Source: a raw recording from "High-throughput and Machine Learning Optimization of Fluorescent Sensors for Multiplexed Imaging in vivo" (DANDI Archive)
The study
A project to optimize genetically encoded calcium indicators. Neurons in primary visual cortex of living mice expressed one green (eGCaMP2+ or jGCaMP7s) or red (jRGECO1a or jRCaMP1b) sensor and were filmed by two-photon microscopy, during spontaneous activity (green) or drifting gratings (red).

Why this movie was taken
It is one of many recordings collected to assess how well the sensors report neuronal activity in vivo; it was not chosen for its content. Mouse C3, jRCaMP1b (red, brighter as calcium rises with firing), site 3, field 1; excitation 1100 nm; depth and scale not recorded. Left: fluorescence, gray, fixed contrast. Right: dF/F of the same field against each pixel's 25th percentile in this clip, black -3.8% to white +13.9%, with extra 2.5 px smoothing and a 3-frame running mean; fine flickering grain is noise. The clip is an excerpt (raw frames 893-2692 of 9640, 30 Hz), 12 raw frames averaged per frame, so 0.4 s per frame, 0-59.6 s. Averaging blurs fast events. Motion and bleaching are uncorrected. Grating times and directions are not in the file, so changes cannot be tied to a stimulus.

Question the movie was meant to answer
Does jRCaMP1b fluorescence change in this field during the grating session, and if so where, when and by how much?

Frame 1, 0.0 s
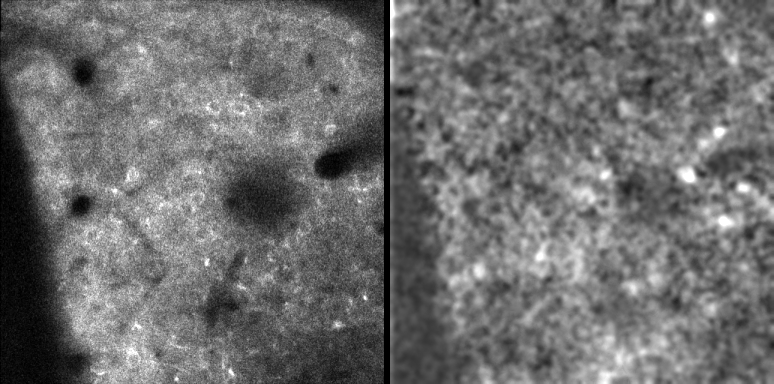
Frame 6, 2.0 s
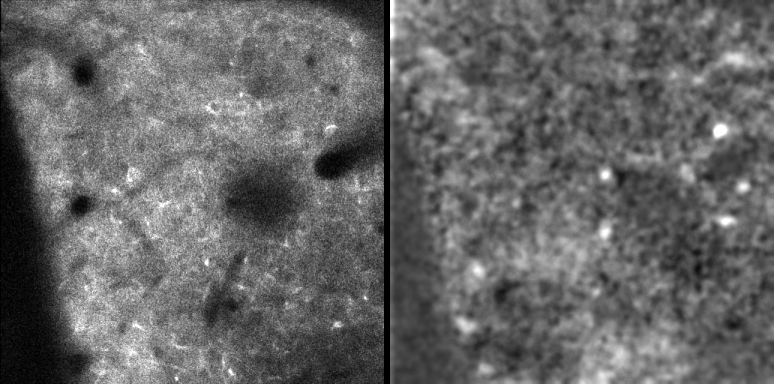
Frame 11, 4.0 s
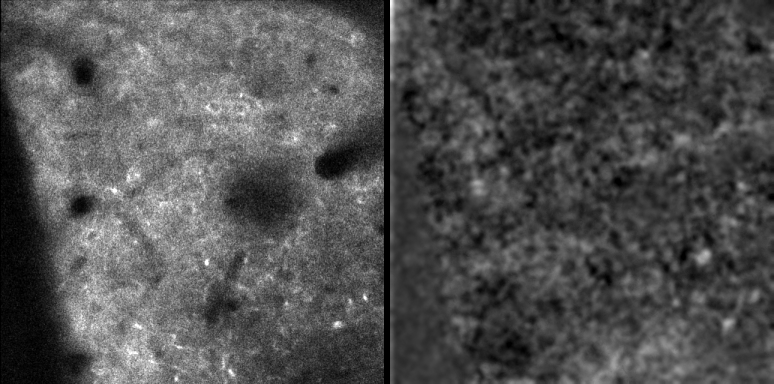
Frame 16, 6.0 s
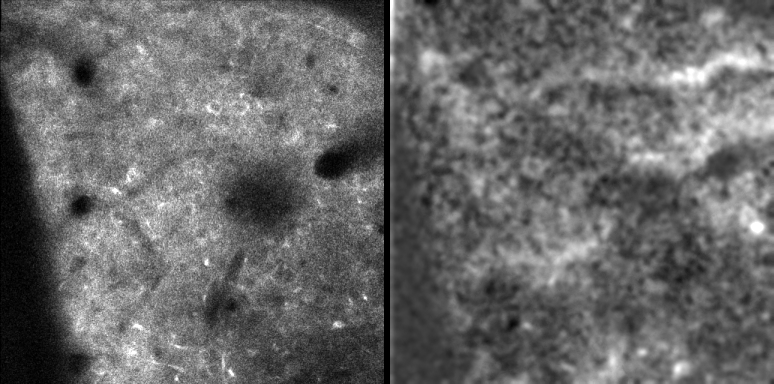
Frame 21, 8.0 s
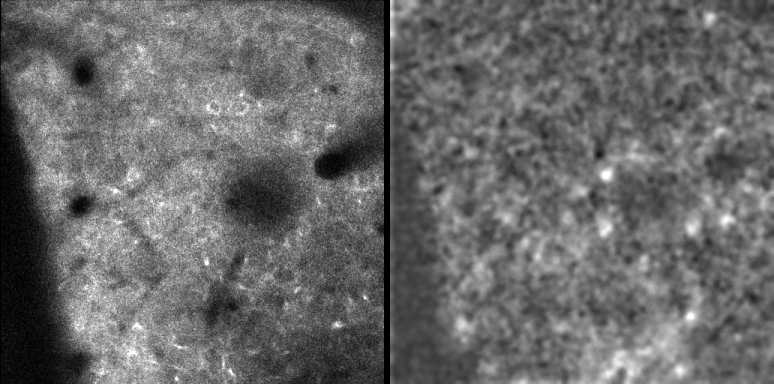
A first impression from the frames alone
Different neurons repeat their activity about 32 s (four cycles) apart. Seen: the site between shadow and large vessel is bright at 0-1.6 s and again at 32.0 s; the ring on the shadow's far, lower side at 6.8-9.2 and 39.2-41 s; the ring toward the lower edge at 22.8-24.8 s (weaker) and 54.4-57.6 s. Near-flank cells active at 1.6-2.0 s are active again at 32-34 s. So the set of active cells, not just the field level, seems to recur every fourth 8 s cycle. Inference: if directions were shown in order with 45 degree steps, four trials is 180 degrees, so orientation-tuned cells responding to both opposite directions would repeat exactly like this. Direction order is not in the file. The clip holds less than two full repeats, and some cells also respond at other times (the lower-edge ring weakly at 47.2 s, near-flank cells at 8 and 24.8 s), so chance is a real alternative.

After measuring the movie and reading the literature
Visual neurons repeat their pattern every fourth trial
In six of six mouse visual cortex recordings the set of active cells partly returned four 8-second trials (32 s) later, as expected if striped patterns were shown in a fixed order and cells prefer a stripe orientation whichever way it moves, though the stimulus order itself is not in the files.

In mouse visual cortex, neurons prefer stripes of one orientation, and many also respond, more weakly, when those stripes move the opposite way. If directions came in order in 45-degree steps, the same cells should partly light up again four trials later. The first reader suggested this from a few cells. What cannot be tested must come first: the stimulus log is missing, and no 60 s clip reaches eight trials, so directions are inferred.

The population result holds in six of six movies. Each recording divides into 40 trials of 241 frames. In the main clip the three pairs of trials four apart are the most similar of 21 (exact p=0.0095, the lowest possible with seven trials), and each of five further movies, one from another mouse with another sensor, reaches the same p. No other lag tested is raised. Static image structure, the most variable pixels and drift do not explain it. Surrogates passed through the same processing do not reproduce its size, though in one movie they account for up to about a third of it.

The cell list is only partly right: two of four named sites support it. The two rings behave as described; the site by the vessel also responds at 39 s, the near-flank cells respond in most cycles, and some cells do not repeat at 32 s. Over six movies the trial four away is second best in 45 of 77 bright sites (about 13 expected), but exceeds half the best response in only 24.

Order appears tied to trial number across recordings. In two of three pairs of site-2 recordings, maps match when trial numbers agree modulo four (p=0.0016 each); the third pair registers poorly and shows nothing, and seven pairs of different sites show no pattern. A spontaneous rhythm would not do this.

Two results count against a stronger claim. Trials agreeing modulo eight match no better than trials four apart, so four orientations repeated in one direction each would also fit. And dark pixels sometimes carry the same excess; leakage from tissue is likely but untested.

The published protocol with these sensors has 4 s blank and 4 s grating, eight directions 45 degrees apart, five repeats, 320 s, matching the 321 s here, without stating order. Orientation tuning with these sensors (PMC4846379, PMC6181368) and null-direction responses (PMC4338011) are established. No source paper was found. The finding is real and ordinary; its use is grouping trials without a log.

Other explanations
1. Chance (the first reader's alternative): lag 4 gives the best of 105 possible pairings in each of six movies, five of which were not used to form the idea; rejected (<1%).
2. Four orientations repeated without reversal, so lag 4 is the identical stimulus: predicts the same peak, and the equal match at differences 0 and 4 fits it well. Not excluded; about 20%. A lag-8 test or the log would decide.
3. Spontaneous network or arousal rhythm of about 32 s: does not predict a match by trial number between separate recordings (2 of 3 site-2 pairs); about 2%.
4. Motion, focus, or static image scaled by field level: drift <=0.05 px; effect survives static-image regression in 6 of 6. Surrogates of this kind are near zero in two of three movies tested, but in movie 245586 they are biased to 0.011-0.038 against the real 0.105, one of eight at p=0.038, so field level explains part of the size there, not all. About 2%. Orientation-dependent axial brain motion was not tested.
5. Light leak or scanner artefact: field-wide light is removed by the local contrast filter. But pixels outside bright tissue also show lag-4 excess in some tests: p=0.029 and 0.019 in two of five movies; with a stricter mask, p=0.010 in 245586 (0.152 when 15 px from tissue) and p=0.029 in the main movie 30 px from tissue (0.34 and 0.35 with 3 and 15 px). Leakage from tissue or weak out-of-focus signal is a guess. About 3%; the single-cell transients of the two rings argue against it.

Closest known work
PMC4846379 (opened; nearest): same sensors, area, grating stimulus and 40 x 8 s structure. It reports transients stable across trials and tuned to orientation; captions say Fig. 3b shows traces for eight directions and Fig. 3 supplement 1 the orientation index. What is left as new: only that a period-four stimulus order can be read from these files without a log.
PMC6181368 (opened passages; Thy1-jRGECO1a mice): gratings in 8 directions, averages of 5 trials, similar orientation index. Differs in sensor delivery.
PMC4338011 (opened passages): mouse V1 calcium imaging, eight directions; null-direction responses measured, two-peaked tuning curves, mean DSI 0.61 awake and 0.45 anesthetized. Partial null-direction response would give a partial lag-4 repeat. Differs: known stimuli, tuning per cell.
PMC6448874 (not opened, abstract only): single-cell orientation tuning to drifting gratings in mouse V1.

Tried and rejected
Non-baselined, linearly detrended maps: lag-4 excess in all six, but drift raises long-lag entries, so baseline-subtracted maps were preferred. Gray-period maps are drift-dominated (r up to 0.41 at lag 6), lag-4 p 0.16-0.38. Grid shift +1 s: 245579 p=0.086, jRGECO1a p=0.076; at +2 s the effect is lost in all five movies testable. Adding the clip-start trial 3 with a late-trial window did not match trial 7 (r -0.132), but that window also missed the known pairs 4-8 and 5-9, so it says nothing. Site-level test in 245577: 1 of 4 partners, at median -0.01 of best; too few sites. Cross-recording pair 245585-245579: no match (p 0.49). Dark-pixel controls ambiguous. Could the processing have made it? The display dF/F panel and its 3-frame mean were not used for the statistics; 12-frame averaging (0.4 s) and a fixed baseline cannot by themselves favour 32 s over 24 or 40 s, and surrogates through the same pipeline did not reproduce the effect size. The 60 s excerpt limits the test to seven trials and lags below 8.

